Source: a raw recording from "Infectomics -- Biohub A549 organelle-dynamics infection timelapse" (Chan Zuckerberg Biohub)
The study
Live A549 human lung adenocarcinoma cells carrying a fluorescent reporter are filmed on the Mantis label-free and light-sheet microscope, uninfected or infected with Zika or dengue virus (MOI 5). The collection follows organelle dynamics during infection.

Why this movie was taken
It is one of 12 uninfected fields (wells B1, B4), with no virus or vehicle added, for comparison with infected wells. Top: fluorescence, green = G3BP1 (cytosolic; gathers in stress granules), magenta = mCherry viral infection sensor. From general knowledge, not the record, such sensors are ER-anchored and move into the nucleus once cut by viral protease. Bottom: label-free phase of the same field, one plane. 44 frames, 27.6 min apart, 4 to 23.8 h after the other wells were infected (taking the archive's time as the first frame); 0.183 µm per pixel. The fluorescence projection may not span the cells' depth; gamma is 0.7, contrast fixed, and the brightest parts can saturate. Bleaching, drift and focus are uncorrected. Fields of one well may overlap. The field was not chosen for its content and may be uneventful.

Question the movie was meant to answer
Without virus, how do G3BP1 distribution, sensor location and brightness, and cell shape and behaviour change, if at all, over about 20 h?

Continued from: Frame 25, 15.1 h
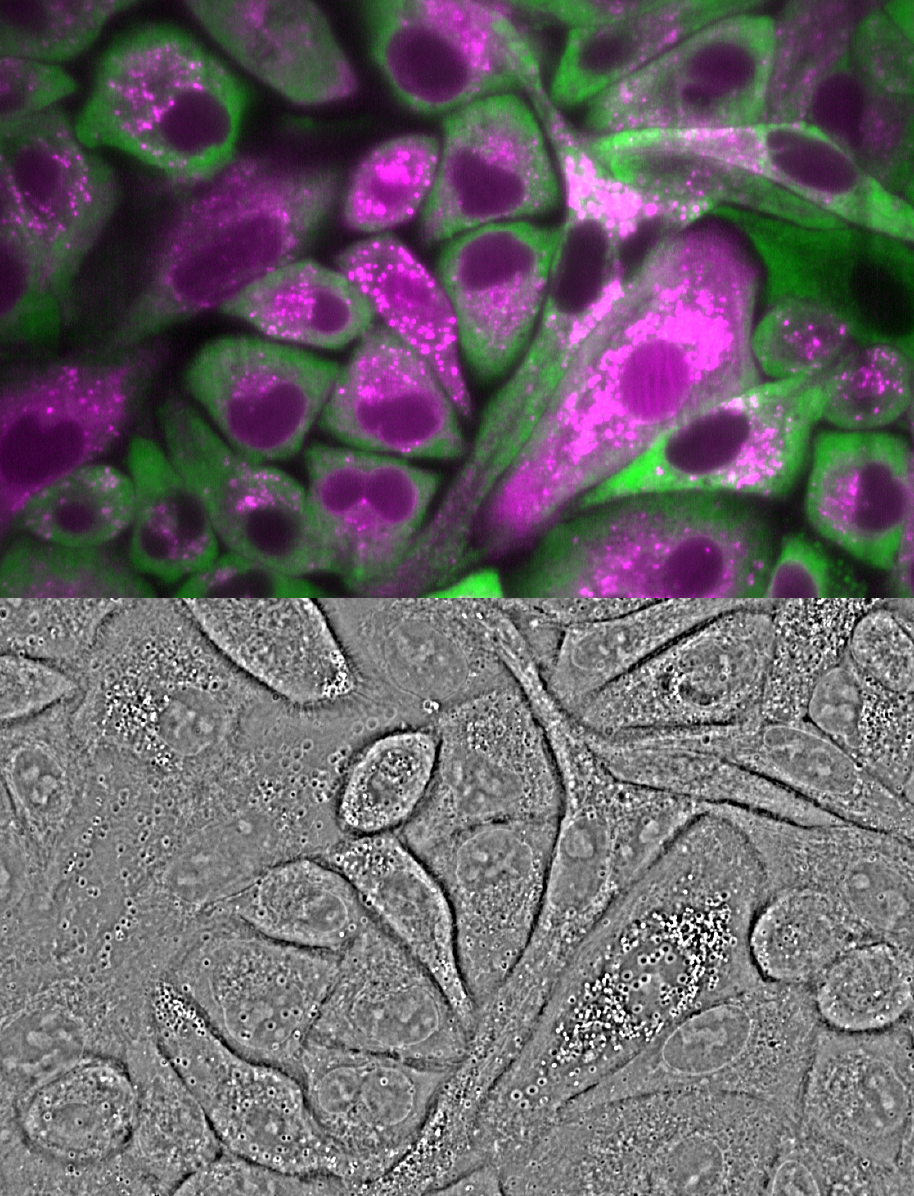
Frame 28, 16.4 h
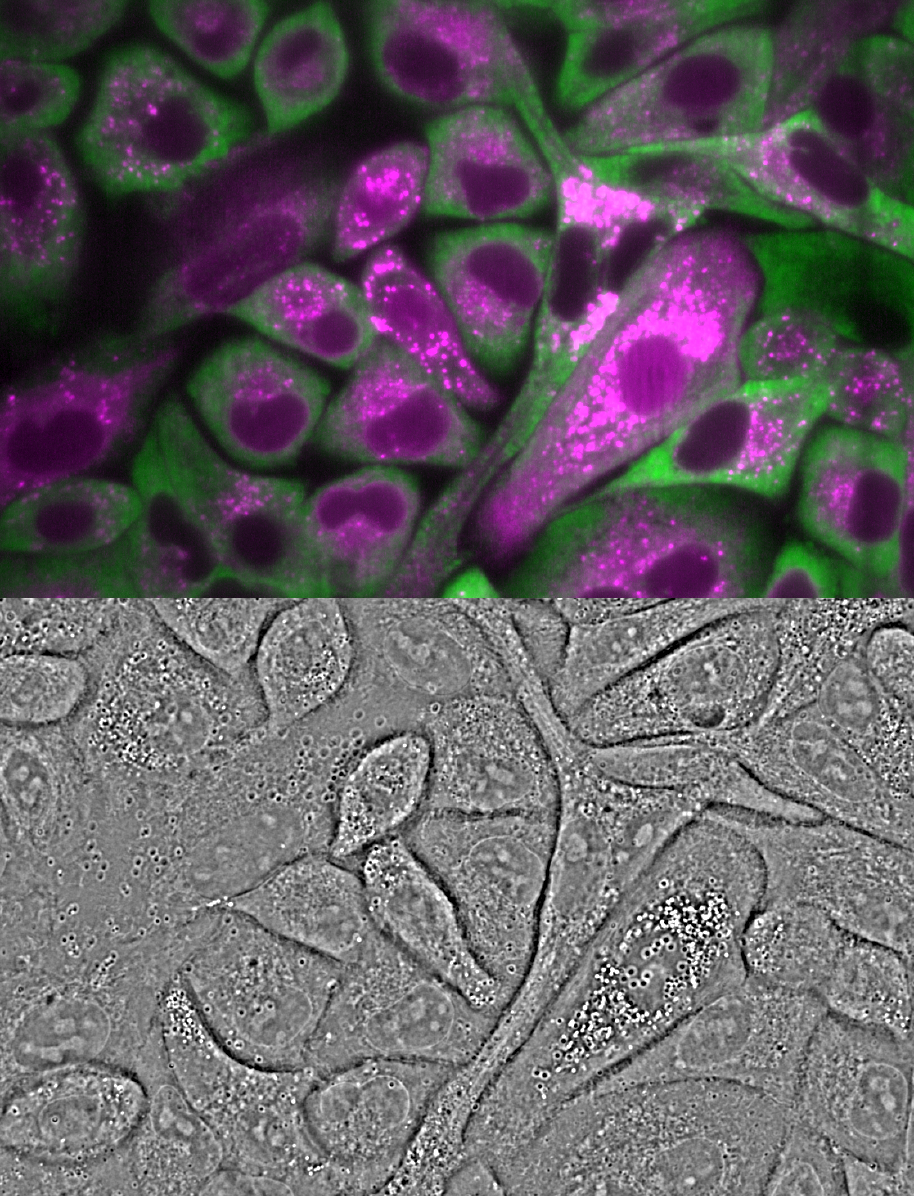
The monolayer completes one more division, and its earlier daughters settle back into interphase. The flat cell near the top, suspected of entering mitosis at 15.1 h, has already given two rounded daughters by 15.5 h, confirming it. By 16.4 h one is teardrop-shaped with a pointed tail, and both contain diffuse mCherry in nuclear areas, consistent with resealed envelopes and renewed import.

The slow pair beside the crescent-shaped cell stays rounded to 15.5 h, then flattens by 16.4 h, almost 3 h after cleavage. Crowding or weak adhesion may have delayed them, but they evidently survived.

The two nuclear lobes now form one curved, continuous nucleus wrapped around a puncta cluster. This favours a single, deeply indented nucleus over two separate ones, and gives no support to missegregation.

The narrow puncta-rich cells elongate without dividing. Dense sensor puncta persist in the two-nucleus and crescent-shaped cells, while G3BP1 remains diffuse without clear granules.

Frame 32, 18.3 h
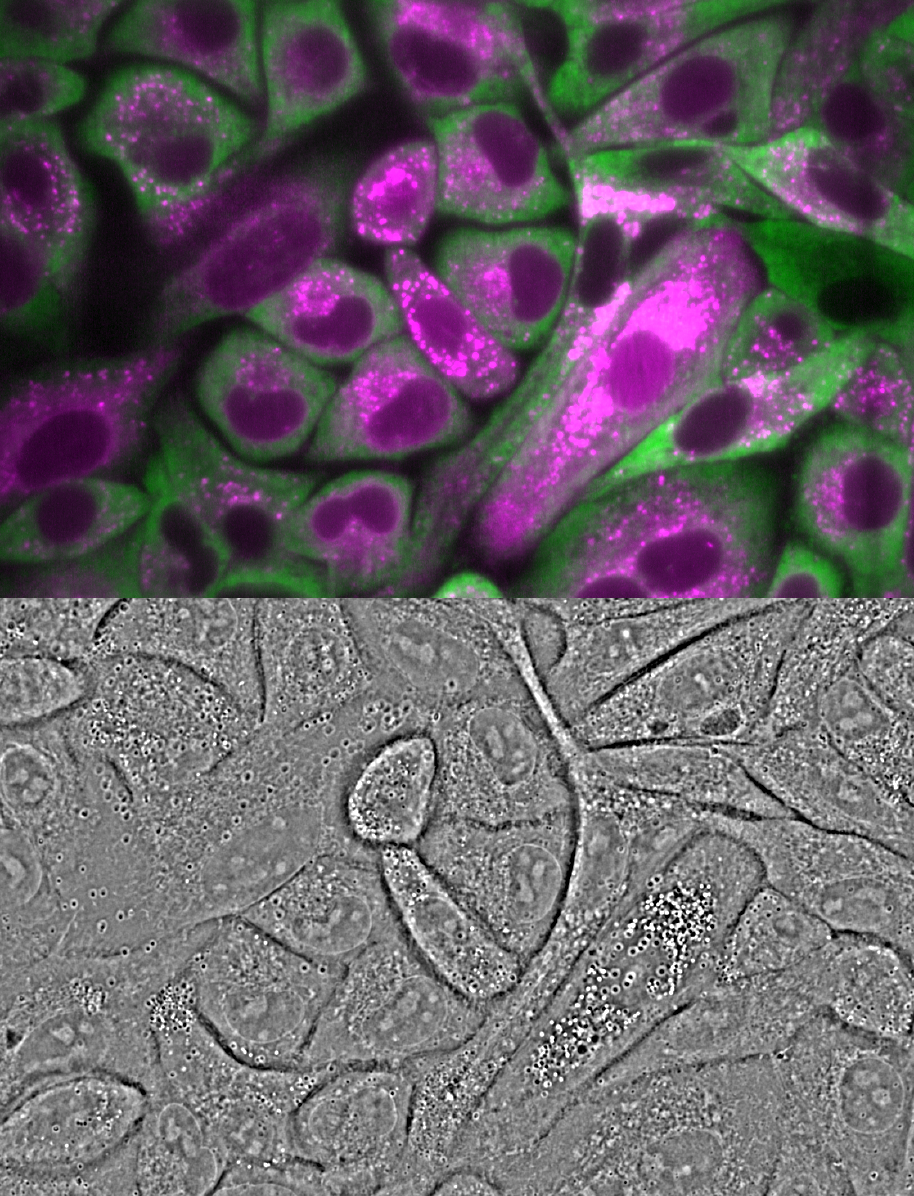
The monolayer enters a quieter phase: no new mitosis is convincing, and the recent daughters consolidate their interphase shape. The teardrop daughter near the top loses its tail and flattens against its sister by 17.8 h. The nucleus of one slow daughter beside the crescent-shaped cell is now clear, supporting a completed mitotic exit.

The two narrow puncta-rich cells move without dividing. The lower one pulls in its tail, broadens around an intact nucleus at 17.4 h, then narrows again; the upper loses its point and stays thick, probably because its adhesions are weak.

In the crescent-shaped cell, sensor puncta pack more tightly beside the nucleus, and the two existing clusters of refractile vesicles draw further apart, leaving mainly large ones over the nucleus. Two neighbours of the puncta-rich cells still have nuclei indented toward a puncta cluster, a shape they have carried since their own mitotic exit. The cluster probably marks the centrosome, where microtubule transport gathers lysosomes, so this is a lasting product of nuclear reassembly more than a new response. G3BP1 stays diffuse, giving no sign of stress.

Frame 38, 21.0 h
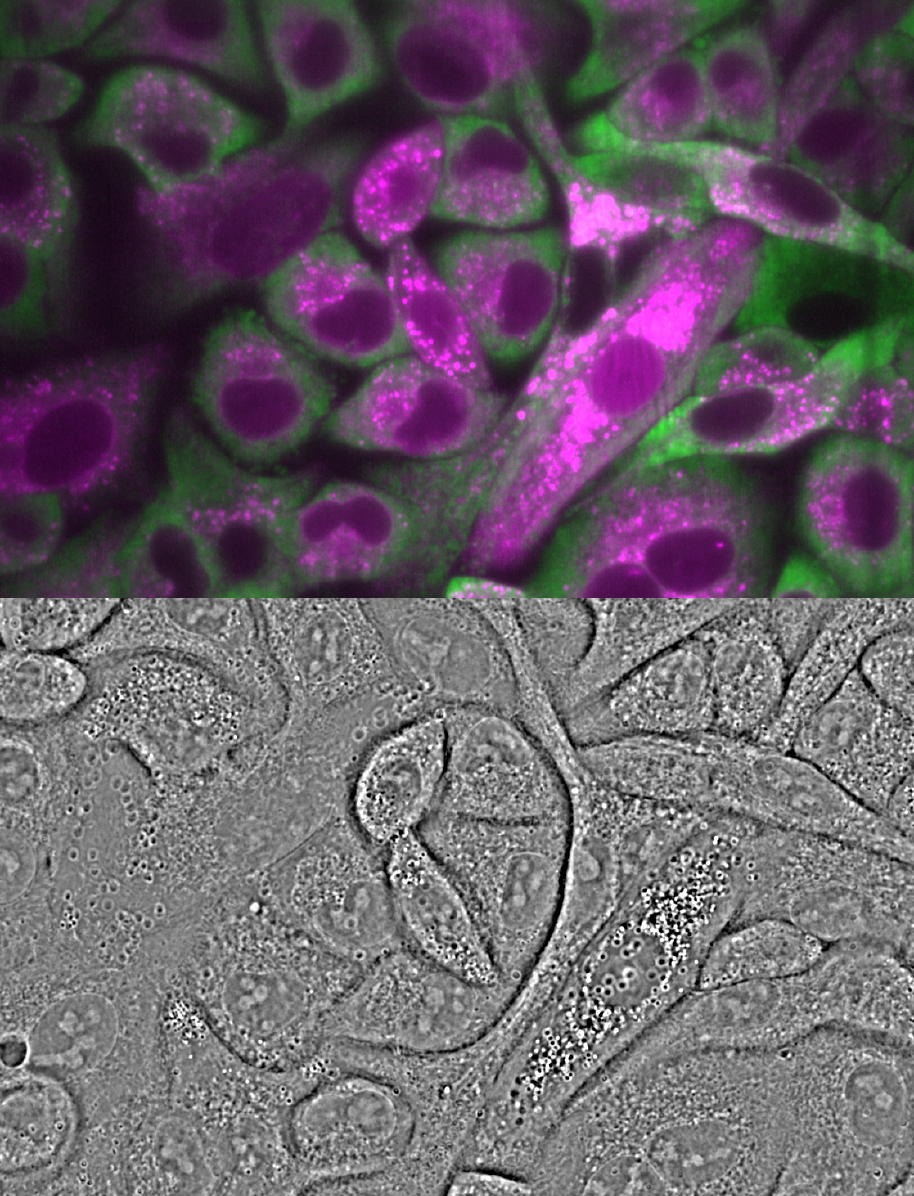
The apparent lull ends as another cell runs through mitosis, in the upper right. It is the formerly nested cell, so that cell was neither digested nor arrested. It keeps a large, clear nucleus to 19.2 h, then rounds with the nucleus gone and mCherry mixed through it at 19.7 h. By 20.1 h it blebs vigorously, probably as the contracting cortex vents pressure during cytokinesis. Two daughters with mCherry-containing nuclear areas are separate by 20.6 h, and both remain compact at 21.0 h. The blebbing was therefore mitotic rather than apoptotic. A dark body beside the mother's nucleus, possibly a vacuole or engulfed material, is not recognisable after rounding.

The two puncta-rich cells still do not divide; the lower shortens and widens at 19.7 h, then draws out into a spindle. The crescent-shaped cell loses its blunt upper end, which narrows from about 25 µm to 18–20 µm, nearly matching the lower half, so it becomes an even strap. Its vesicles stay in two clusters, one on each side of the nucleus.

G3BP1 remains diffuse without clear granules; its dimmer, softer signal may reflect focus or bleaching.

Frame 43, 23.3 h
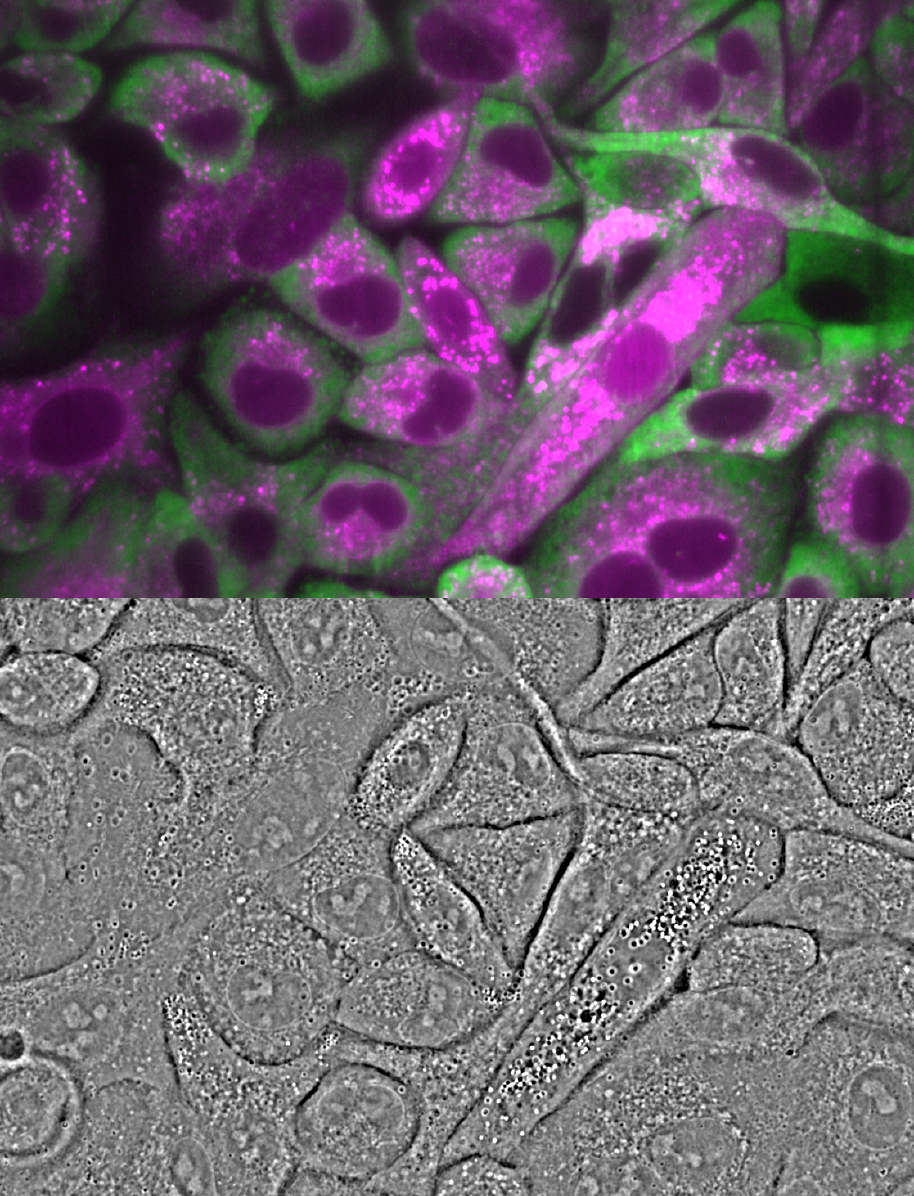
The monolayer ends this stretch in interphase, with no new mitosis convincing. The last dividing pair, in the upper right, completes its exit: both compact daughters flatten into angular cells with distinct nuclei, supporting the reading that their mother's blebbing was mitotic.

The crescent-shaped cell regains a broader, blunt upper end while its lower tip draws out, yet most of its body stays an even strap and the nucleus moves little. It has returned toward its shape before 20 h, so this is probably fluctuating adhesion and cortex at the two ends more than migration or a reversal of polarity. The two-nucleus cell keeps its two separate nuclei, each with its own outline, with sensor puncta gathered in shared clusters at both ends, which supports true binucleation. The upper puncta-rich cell narrows into a spindle without dividing, and its puncta ring an intact nucleus.

G3BP1 remains diffuse without clear granules even in the cells most loaded with puncta. Persistent accumulation therefore need not trigger stress granules. Perinuclear puncta and faint nuclear mCherry are a virus-free baseline, but a typical nucleus still holds only about two-thirds of the signal around it.

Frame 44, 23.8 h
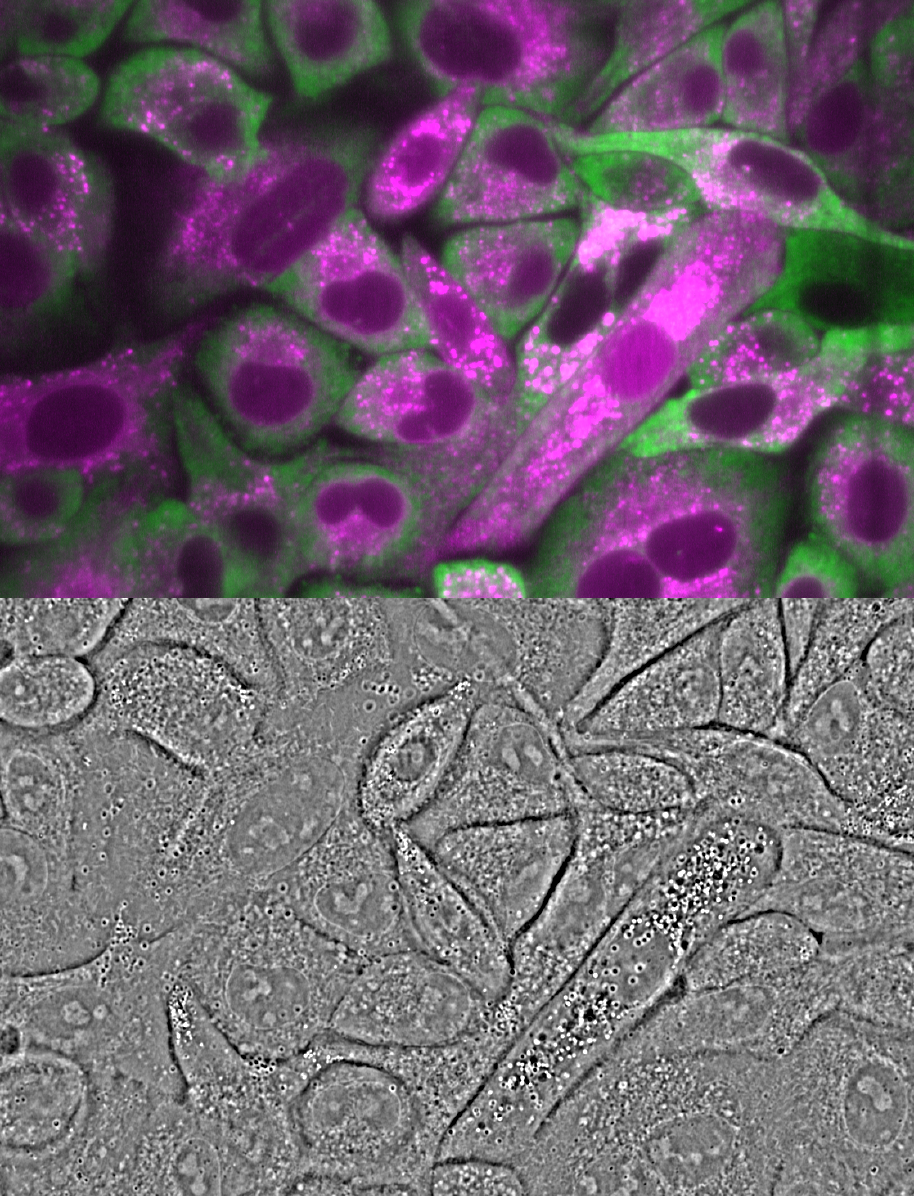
The monolayer stays in interphase through this last interval, with no cell rounding up or losing its nucleus. The upper puncta-rich cell draws its top end into a point, while puncta in the lower one lie more toward its lower tip. The crescent-shaped cell keeps its blunt upper end and drawn-out lower tip.

Several nuclei remain indented or flattened beside sensor-rich cytoplasm, including that of the round cell left of the puncta-rich pair. This fits organelles gathering around the centrosome, though focus may contribute. Thin mCherry lines along the large elongated nucleus are probably envelope folds.

G3BP1 remains diffuse. Tiny G3BP1-positive spots along the round cell's margin, already there at 21.0 h, are more likely protrusions seen end-on than stress granules. Over 20 h without virus, then, these cells divide repeatedly, carry perinuclear puncta and variable but weak nuclear mCherry, and show no clear stress granules. Nuclei that outshine their own cytoplasm, or bright granules inside the cytoplasm, would stand out against this baseline.

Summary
These A549 cells formed a living, cycling monolayer in which G3BP1 stayed dispersed in the cytoplasm, as expected where translation is not strongly stressed. The sensor collected in perinuclear puncta, probably lysosomes or autophagic bodies, with weaker, variable diffuse mCherry in nuclei. Eleven cells divided in view, starting with the spindle-shaped cell at 4.5–5.4 h, and about three more probably divided at the field edges between 8.6 and 10.4 h. Most divisions fell between 7.2 and 15.5 h; the last, in the formerly nested cell, ran from 19.7 to 20.6 h. Each mother lost its nuclear outline, mixed nuclear mCherry through the cell, rounded and cleaved. Daughters inherited sensor puncta and usually rebuilt mCherry-containing nuclei within about an hour, often indented around the puncta cluster, but respreading was uneven and took almost 3 h in one pair (13.7–16.4 h). Between divisions, cells remodelled without dying visibly: the crescent-shaped cell became an even strap by 21.0 h, then regained a blunt upper end. By 23.8 h every followed cell was in interphase and packing was tighter.

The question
Without virus, G3BP1 showed no lasting redistribution: it was diffuse and excluded from nuclei at 4.0, 9.5, 13.2, 18.3 and 23.8 h, and no granules formed in mitotic cells. The display can show granules, since they are obvious in a dengue-infected field of the same plate, although in wild-type A549 cells such bodies may be RNase L-dependent bodies rather than stress granules (PMC10830107). Sensor location changed transiently at mitosis, while puncta moved and clustered in interphase. Nuclear mCherry stayed at about two-thirds of the surrounding cytoplasm (median ratio 0.65–0.70) throughout; in that dengue field it rose from 0.64 to 2.3. Nuclear excess over cytoplasm, not mere presence, is therefore the useful readout. Mean sensor signal rose about 17% while G3BP1 fell about 15%, and their ratio rose by a third or more here and in two other fields of the well. Sensor accumulation, G3BP1 bleaching or both could explain this. Shape changed mainly through division, respreading and crowding. Granules that are small, out of plane or shorter than 27.6 min could be missed.

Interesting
1. Ten of the eleven fully seen divisions finished by 15.5 h. Yet two other fields of this well show at least five divisions after that time, so a well-wide slowdown is unlikely; local crowding or chance fits better. Counting mitoses across all 12 control fields against local density would test this.

2. The first mother's two daughters both remained narrow, thick and puncta-rich for about 18 h, like her. They may have inherited a weak-adhesion state or heavy organelle load; the resemblance is clear, the mechanism a guess. Lineage tracking with lysosome dye and paxillin labelling could separate these.

3. Nuclei indented toward sensor puncta took that shape as they re-formed after mitosis (10.0–15.5 h), and one stayed deeply lobed to the end. Microtubules around the former spindle pole may mould the closing envelope: in HeLa cells, misplaced microtubules at telophase gave lobulated nuclei (PMC4350100). I am fairly confident of the timing, not the cause. Imaging centrosome, lamin and lysosomes in three dimensions through mitotic exit, with gentle microtubule depolymerisation, would test it.

